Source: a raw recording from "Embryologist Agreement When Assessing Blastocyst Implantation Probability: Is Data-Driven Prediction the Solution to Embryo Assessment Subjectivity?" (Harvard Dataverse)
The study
Embryologists and a model graded videos of human IVF embryos for implantation probability, to examine how subjective embryo assessment is and whether data-driven prediction could help. There are no treatment or control groups.

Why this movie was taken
It is one recording of the collection, not chosen for any event, and may be uneventful. It shows one living human embryo in a round microwell of a time-lapse incubator (EmbryoScope-type, inferred). Grey is label-free transmitted light at one focal plane; the large ring is the well wall. There are 483 frames (about 477 distinct), about 15 min apart, from 1.6 to 122.0 h on the instrument's clock (zero inferred to be insemination): frame 100 = 26.3 h, 200 = 51.4 h, 300 = 76.3 h, 400 = 101.3 h. No stimulus or treatment is recorded; insemination method, culture conditions, this embryo's grade and outcome, and pixel size are not given. The movie was resampled from 637 source frames, so some repeat; later frames without an embryo were cut. It comes from compressed video, shrunk to 360 px, with corner labels blanked, fixed contrast and no registration. Abrupt whole-field shifts in position, focus or brightness are probably instrumental.

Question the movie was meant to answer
How does this embryo's appearance change over the recording, and when?

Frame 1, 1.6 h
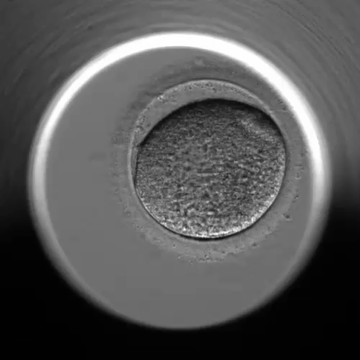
The egg here is still a single cell, at a stage when a fertilised human egg would be finishing meiosis. Its cytoplasm is packed with organelles, whose refractive differences give the granular texture, and the glycoprotein zona pellucida surrounds it, with particles studding its outer part. The egg fills most of the shell but leaves a crescent of perivitelline space along one side, where its surface is pulled back and slightly flattened.

In other human embryos, sperm-triggered calcium oscillations restart meiosis and release cortical granules that harden the zona. A second polar body is extruded within a few hours, pronuclei form and later break down, and cleavage begins at about a day. Maternal stores drive these first divisions until the embryonic genome takes over around the four- to eight-cell stage; compaction and a fluid-filled blastocyst follow. This recording asks when this embryo reaches such steps, and whether it does.

No pronuclei are visible, as expected this early, and I cannot identify a polar body with confidence; a small angular feature at the edge of the crescent is only a candidate. So fertilisation is not yet shown. The absence of cumulus cells this early probably points to denudation for ICSI, though the method is not recorded.

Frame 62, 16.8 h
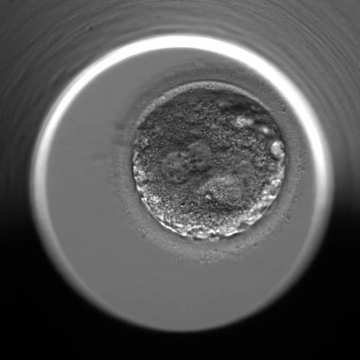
The egg has become a zygote: two adjoining pronuclei are visible from about 10 h, clear by 11.3 h, and still intact at 16.8 h. Dark spots inside them, some near their shared border, are probably nucleolar precursor bodies. In other human zygotes, microtubules and dynein bring the pronuclei together and DNA replicates before they break down. This pair now supplies the evidence of fertilisation missing earlier.

A local bulge of the egg surface around 4.1 h, followed by small rounded bodies there, fits second polar body extrusion, though their identity is uncertain.

A smooth, organelle-poor disc about a third of the egg's width had already formed by 3.1 h, well before any pronucleus. It blurred from about 6 h, and a similar pale patch later lies beside the pronuclei. This is probably cleared cytoplasm; smooth endoplasmic reticulum clusters in other eggs are smaller, about 10-18 µm [PMC8695965]. The early disc makes a third, out-of-focus pronucleus less likely, without excluding it.

Between about 9 and 11.8 h the cell spread into the crescent of perivitelline space and its smooth margin became scalloped, remaining so since. Cortical actomyosin remodelling or membrane blebbing could explain this; swelling is possible, but volume is not measured.

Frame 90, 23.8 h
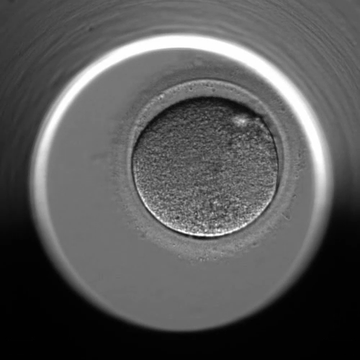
The zygote has left interphase and probably entered its first mitosis. Both pronuclei, still adjoining and with nucleolar precursor bodies partly gathered along their shared border, persist at 22.3 h but have faded by 22.6 h, placing envelope breakdown within about 15 minutes. In other zygotes, CDK1-cyclin B drives lamina disassembly and chromosome condensation, freeing both parental chromosome sets for the spindle; neither chromosomes nor spindle can be seen here.

The cortex changed just before the nuclei did. The margin was still scalloped at 22.1 h, but by 22.3 h it was smooth and the cell had begun to leave the zona, with both pronuclei still visible; the perivitelline space then widened further by 23.8 h. This suggests cell-cycle-linked cortical tension and rounding, as in mouse zygotes, whose distorted surface smooths around envelope breakdown [PMC8713988], though fluid loss could contribute. Its reversal makes the earlier scalloping look like a temporary surface state.

The paler patch shrank, became a diffuse streaky region at 22.6 h, then vanished as granular organelles spread evenly. Without a clear envelope or precursor bodies, it was probably organelle-poor cytoplasm or smooth ER rather than a third pronucleus, though that is not excluded. No cleavage furrow is visible yet.

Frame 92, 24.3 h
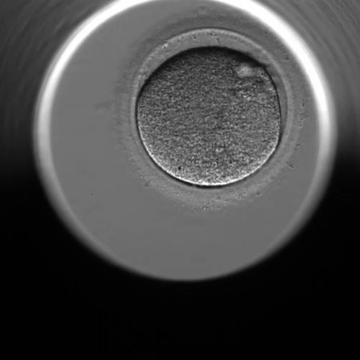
The zygote is still one cell about two hours after its pronuclei disappeared, so it is probably still in the first mitosis, with no sign of cytokinesis yet. Its outline stays smooth and nearly round, the perivitelline space is about as wide as at 23.8 h, and no furrow or elongation is visible. The whole well and embryo moved together, so that displacement is instrumental, not movement by the cell.

The granular organelles remain evenly spread, without nuclei re-forming. In other human zygotes, this is when a spindle gathers and aligns both parental chromosome sets, and the spindle checkpoint delays anaphase until they are attached; none of that can be resolved here.

The pale body by the angular notch in the cell margin persists, slightly broader and softer. It is probably a polar body lying above or below the focal plane, though a local surface fold is possible; its small change could be focus and does not show that a furrow is starting there.

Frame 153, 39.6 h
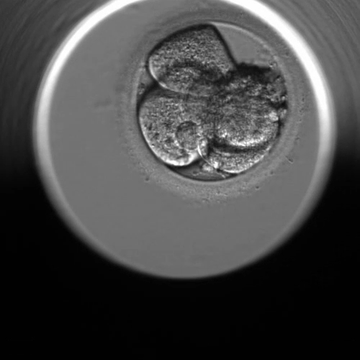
The embryo has completed its first cleavage and its second round, reaching two cells by 25.8 h and probably four by 38.1 h. The zygote was elongated but undivided at 25.6 h; two large, overlapping blastomeres replaced it by 25.8 h, a little over three hours after pronuclear breakdown. They shifted, then rounded up, until one showed a furrow at 36.6 h and separated by 36.8 h; its sister divided about an hour later. These cleavages partition existing cytoplasm without growth, probably still largely under maternal control.

The first division also left a cluster of small rounded bodies along one side, already present at 25.8 h. They are probably cytoplasmic fragments, pinched off as cortical actomyosin lost stability around cytokinesis. In other human embryos, some fragments contain chromosomes; that cannot be judged here. Fewer are distinct by 39.6 h, perhaps because cells cover them or reabsorb some.

Blastomere overlap makes the final count uncertain. A circular outline over one cell could be a nucleus, but a similar body lay near there at 30-34 h and was still visible at 36.8-37.1 h, as the embryo divided, which makes an overlying fragment more likely. The earlier candidate polar body can no longer be distinguished from the fragments.

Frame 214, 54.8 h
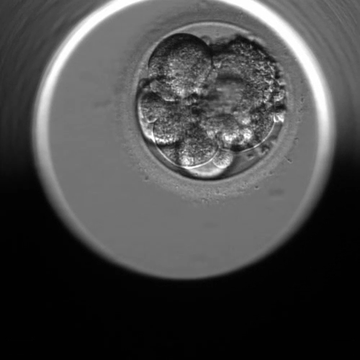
The embryo paused in a long interphase, then entered its third round of cleavage. The roughly four blastomeres shifted against one another but did not clearly divide from 39.6 to 50.1 h. Cleavage then began abruptly: by 50.3 h the large outlines had broken into several smaller profiles, and reorganisation continued to about 53 h. By 54.8 h there are probably six to eight cells, though overlap and fragments prevent a firm count. In other human embryos this long cycle allows DNA replication, and major embryonic genome activation begins around these stages; transcription cannot be seen here.

One blastomere developed a smooth, organelle-poor area with scattered dark spots by 42.1 h, clearest at 44.6 h, then regained more even granularity by 49.8 h. This resembles the zygote before mitosis and probably reflects cell-cycle-linked organelle redistribution. The circular outline over it faded at 49.8-50.1 h, just before this division. A nucleus would do so, but the similar body seen through the previous division favours a fragment that was displaced or covered.

Fragments persist, and smooth, pale rounded bodies in the perivitelline space at 54.8 h may be new fragments or blebs. Compaction has not begun: individual cell outlines remain distinct.

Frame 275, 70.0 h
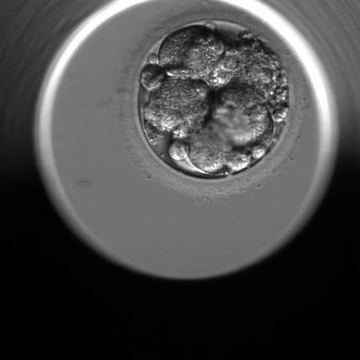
The embryo rearranged its blastomeres early in this interval, then held a fairly stable arrangement, probably largely in interphase, before shifting again. Between 54.8 and 59.8 h the cells spread into the perivitelline space, and the pale bodies there became crowded or covered. From 62.5 to 67.5 h most neighbours kept their places. By 70.0 h the left-hand cells had regrouped, with one broader profile replacing smaller ones and a gap reopening beside the zona. Asynchronous mitotic rounding or a new cleavage could cause this, but so could cells sliding over one another; no furrow is resolved, and I would still estimate about six to nine cells.

The smooth, blurred disc, prominent from 57.3 h, is probably a blastomere above or below the focal plane rather than a blastocoel, since no epithelium surrounds it.

Fragments persist, several now rounder and distinct. Cell borders remain clear, so cadherin- and actomyosin-driven compaction, known from other embryos, has not visibly begun; the closer packing at 59.8 h was not sustained.

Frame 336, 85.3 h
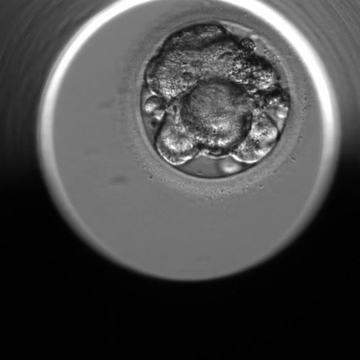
The embryo resumed cleavage, then began to compact. Between 70.0 and 77.5 h its large blastomeres gave way to more, smaller profiles, giving probably ten or more cells, though overlap and fragments prevent a count. This makes division a likelier reason for the 70.0 h rearrangement, and the blurred disc's replacement by smaller profiles supports its being a blastomere.

Borders softened in parts of the embryo by 80.3 h, and at 82.8 h most of the central cells formed one granular mass with few visible boundaries. In other human embryos, actomyosin contractility pulls cells together while E-cadherin holds their contacts. The perivitelline space also reopened as the mass drew in, but a rounded cell and fragments stayed outside, so compaction looks partial.

By 85.3 h the mass has split into lobes around a large, dark-edged granular disc, broader than most cells at 75.0 h. It may be a cluster bulging out of focus, a rounded cell or partial decompaction; an early blastocoel is possible, but neither clear fluid nor a surrounding epithelium is visible.

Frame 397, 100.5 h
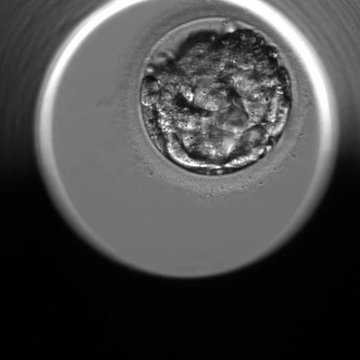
The embryo completed a more convincing compaction and probably began to cavitate. The large disc at 85.3 h was gone by 87.8 h, and another broad rounded profile appeared at about 89-90 h before it too merged. A rounded cell or out-of-focus cluster fits best; disappearance alone would not exclude a small cavity that emptied. By 90.3 h the lobes were merging, and at 93.0-95.5 h most cell borders were lost in one granular morula, while rounded bodies, probably fragments, stayed outside.

Pale patches appeared within the mass from 93.0 h. From about 96.8 h the mass drew away from the zona, and at 98.0-98.5 h granular cells or lobes bulged outside it; by 99.8 h it again had one main outline, so they were covered or incorporated. By 100.5 h the interior shows angular clefts and pale areas, with a thin, flattened band of cells along the lower margin. In other embryos, outer cells seal tight junctions and pump sodium, drawing in water that opens such spaces and merges them into a blastocoel. That probably fits here, but with no single smooth cavity or distinct inner cell mass, folds between cells remain possible.

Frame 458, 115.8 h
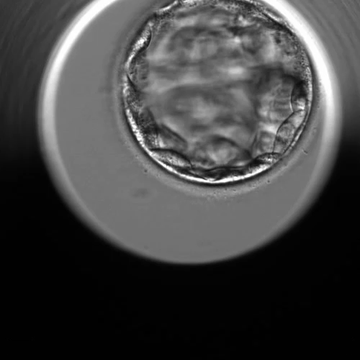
The embryo opened an early blastocoel, lost it in an abrupt collapse, then refilled to become an expanded blastocyst. From 100.8 to 101.8 h pale spaces merged into a cavity bounded by sharp cell faces and a cellular rim. By 102.0 h, one frame later, the embryo had pulled away from the zona, its profile about a quarter smaller and its interior opaque and folded, with rounded bodies left outside. Sudden fluid loss explains this best; a leaking junction or contracting cells could cause it, and neither is visible.

The embryo still looked collapsed at 103.0 h, refilled the zona by about 104.3-104.8 h and had one clear cavity again by 105.5 h, so its epithelium resealed. The rounded granular mass, compact at 108.0 h, is probably the inner cell mass, and the thin surrounding layer the trophectoderm.

Further expansion came in steps: little widening to 108.0 h, about 15% by 110.8 h, a pause with perhaps a slight narrowing near 113.8 h, then more by 115.8 h, just over a fifth in all. The zona thinned as the embryo stretched it. In other blastocysts, Na/K-ATPase-driven water entry behind tight junctions builds this pressure.

Trophectoderm cells are flattened in places but still bulge inward near the mass, which now looks looser, perhaps through focus. Hatching is not evident.

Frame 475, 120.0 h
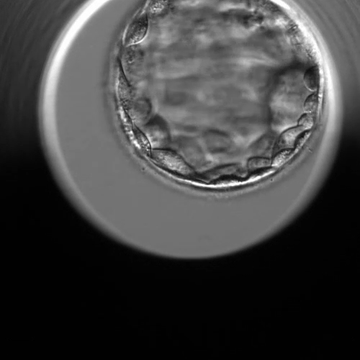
The blastocyst is still expanding, without a visible collapse, so its trophectoderm seal is holding while fluid probably continues to enter the cavity. It widens only slightly until 118.5 h, then faster to 120.0 h, ending roughly a tenth wider than at 115.8 h. The zona is stretched thinner and now closely lined by cells.

More trophectoderm profiles line the margin beside the probable inner cell mass: a small rounded cell appears between two larger neighbours by 118.0 h, and a row of small, inward-bulging cells is present at 120.0 h. Cell division probably contributes, and would supply cells for a growing epithelium, but stretching could also bring cells into the focal plane; no furrow is seen.

The blurred lobe against that wall has kept its place and gained a clearer curved edge. It may be the inner cell mass out of focus, though a bulging trophectoderm cell remains possible. No cells protrude through the visible zona; the cropped upper margin cannot be judged.

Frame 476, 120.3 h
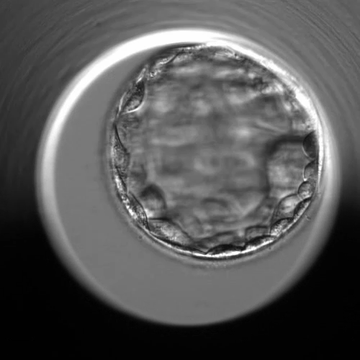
The blastocyst stays expanded, so its trophectoderm is still holding back cavity fluid; any further widening in these 15 minutes is very slight. Embryo and well moved together, so the large displacement is instrumental, but it brings the previously cropped upper margin into view. There the trophectoderm continues as a thin, flattened layer, and no cells protrude through a gap in the zona. Hatching therefore remains unseen in this plane, although contact with the well wall obscures part of the zona.

The row of small, inward-bulging cells beside the blurred lobe keeps the same order, which makes it a stable part of the epithelium and not a passing focus effect. It does not show whether recent division produced them, and no new furrow is visible. The lobe also keeps its place and edge, so it is still only a possible inner cell mass. On the opposite wall, a dome-shaped cell looks sharper and its neighbour fainter, probably through small changes in focus or cell shape.

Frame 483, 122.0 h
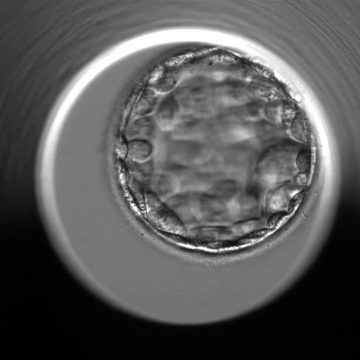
The blastocyst lost some cavity fluid in a brief partial contraction. It stayed fully expanded to 121.0 h, then within one 15-minute step, by 121.3 h, had narrowed by roughly 8-9% in diameter. If the shape is near-spherical, that means nearly a quarter of its volume, a contraction in the usual terms, which reserve collapse for losses above half [PMC6993169]. Recovery by 122.0 h is slight, about 1-2% of the original width. The zona narrowed with the embryo, fitting elastic recoil as pressure fell.

As stretch eased, trophectoderm cells rounded inward: dome-shaped profiles now stand out along both side walls, and one projects into the cavity on a narrow base. In other blastocysts, actomyosin contraction or a transient tight-junction leak, sometimes around cell division, causes such collapses and pumping refills the cavity; neither trigger is visible here.

The lobe beside the small-cell row persists, still a possible inner cell mass. A granular knob beneath the projecting cell and an angular peak near the well wall could reflect local zona deformation, but no cell clearly escapes, so hatching is unshown when the recording ends.

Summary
A human embryo first divides fixed cytoplasm using maternal stores, then its cells adhere, polarise and seal an epithelium that pumps fluid. This egg showed two pronuclei from about 10 h, lost them between 22.3 and 22.6 h, and became two blastomeres between 25.6 and 25.8 h, with probable fragments alongside. It divided again from 36.6 h, reaching probably four cells by 38.1 h, and again from 50.3 h, with six to eight by 54.8 h and ten or more by 77.5 h. Compaction began partially at 80.3-82.8 h, loosened into lobes at 85.3 h, and was more complete by 93.0-95.5 h. An early cavity opened by 101.0-101.8 h, collapsed by 102.0 h and had refilled by 105.5 h. The trophectoderm then held fluid well enough to expand the blastocyst and stretch the zona through 121.0 h; by 121.3 h it had partly contracted. From other work, Na/K-ATPase pumping and tight junctions drive expansion; neither was imaged. Hatching was not shown.

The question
The movie answers this clearly for the main stages and partly for detail. The embryo changed from a single cell (1.6 to 25.6 h) to distinct blastomeres with fragments (70.0 h), then an expanded blastocyst (115.8 h) that partly contracted by the end (122.0 h). Successive frames bracket pronuclear loss (22.3-22.6 h), first cleavage (25.6-25.8 h), compaction (80.3-95.5 h), first cavity (100.8-101.8 h), its collapse (101.8-102.0 h), refilling (to 105.5 h) and late contraction (121.0-121.3 h). Exact cell counts, later division times, polar body identity and the inner cell mass remain uncertain because cells overlap in one focal plane. Implantation potential cannot be judged from this recording alone.

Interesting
1. The zygote's margin became scalloped from about 9 h and smoothed at 22.3 h, one frame before the pronuclei disappeared. Cell-cycle control of cortical tension could explain this; mouse zygotes also smooth around envelope breakdown [PMC8713988]. I am confident of the timing but unsure of the cause. Imaging live actin and myosin markers and measuring surface tension in donated research zygotes would test it.

2. Compaction appeared in steps: a mass at 82.8 h, lobes at 85.3 h, then a fuller morula, with rounded bodies left outside. Mitotic rounding may briefly loosen adhesion, and some outside bodies may be excluded cells. Confidence is moderate, since focus contributes. Three-dimensional imaging with DNA and membrane markers would test both, and sequencing the excluded bodies would show whether they carry abnormal chromosomes.

3. The embryo lost fluid abruptly twice. At 102.0 h the young cavity vanished and the embryo's profile shrank by about a quarter, within an unstretched zona; at 121.3 h the expanded blastocyst narrowed by 8-9%, with the zona following and trophectoderm cells rounding. This suggests an elastic zona and a brief leak or contraction, and the first recovery shows the epithelium can reseal. I am confident of both events, not the trigger. Fluorescent dextran, junction and myosin reporters, and myosin inhibition could separate these.

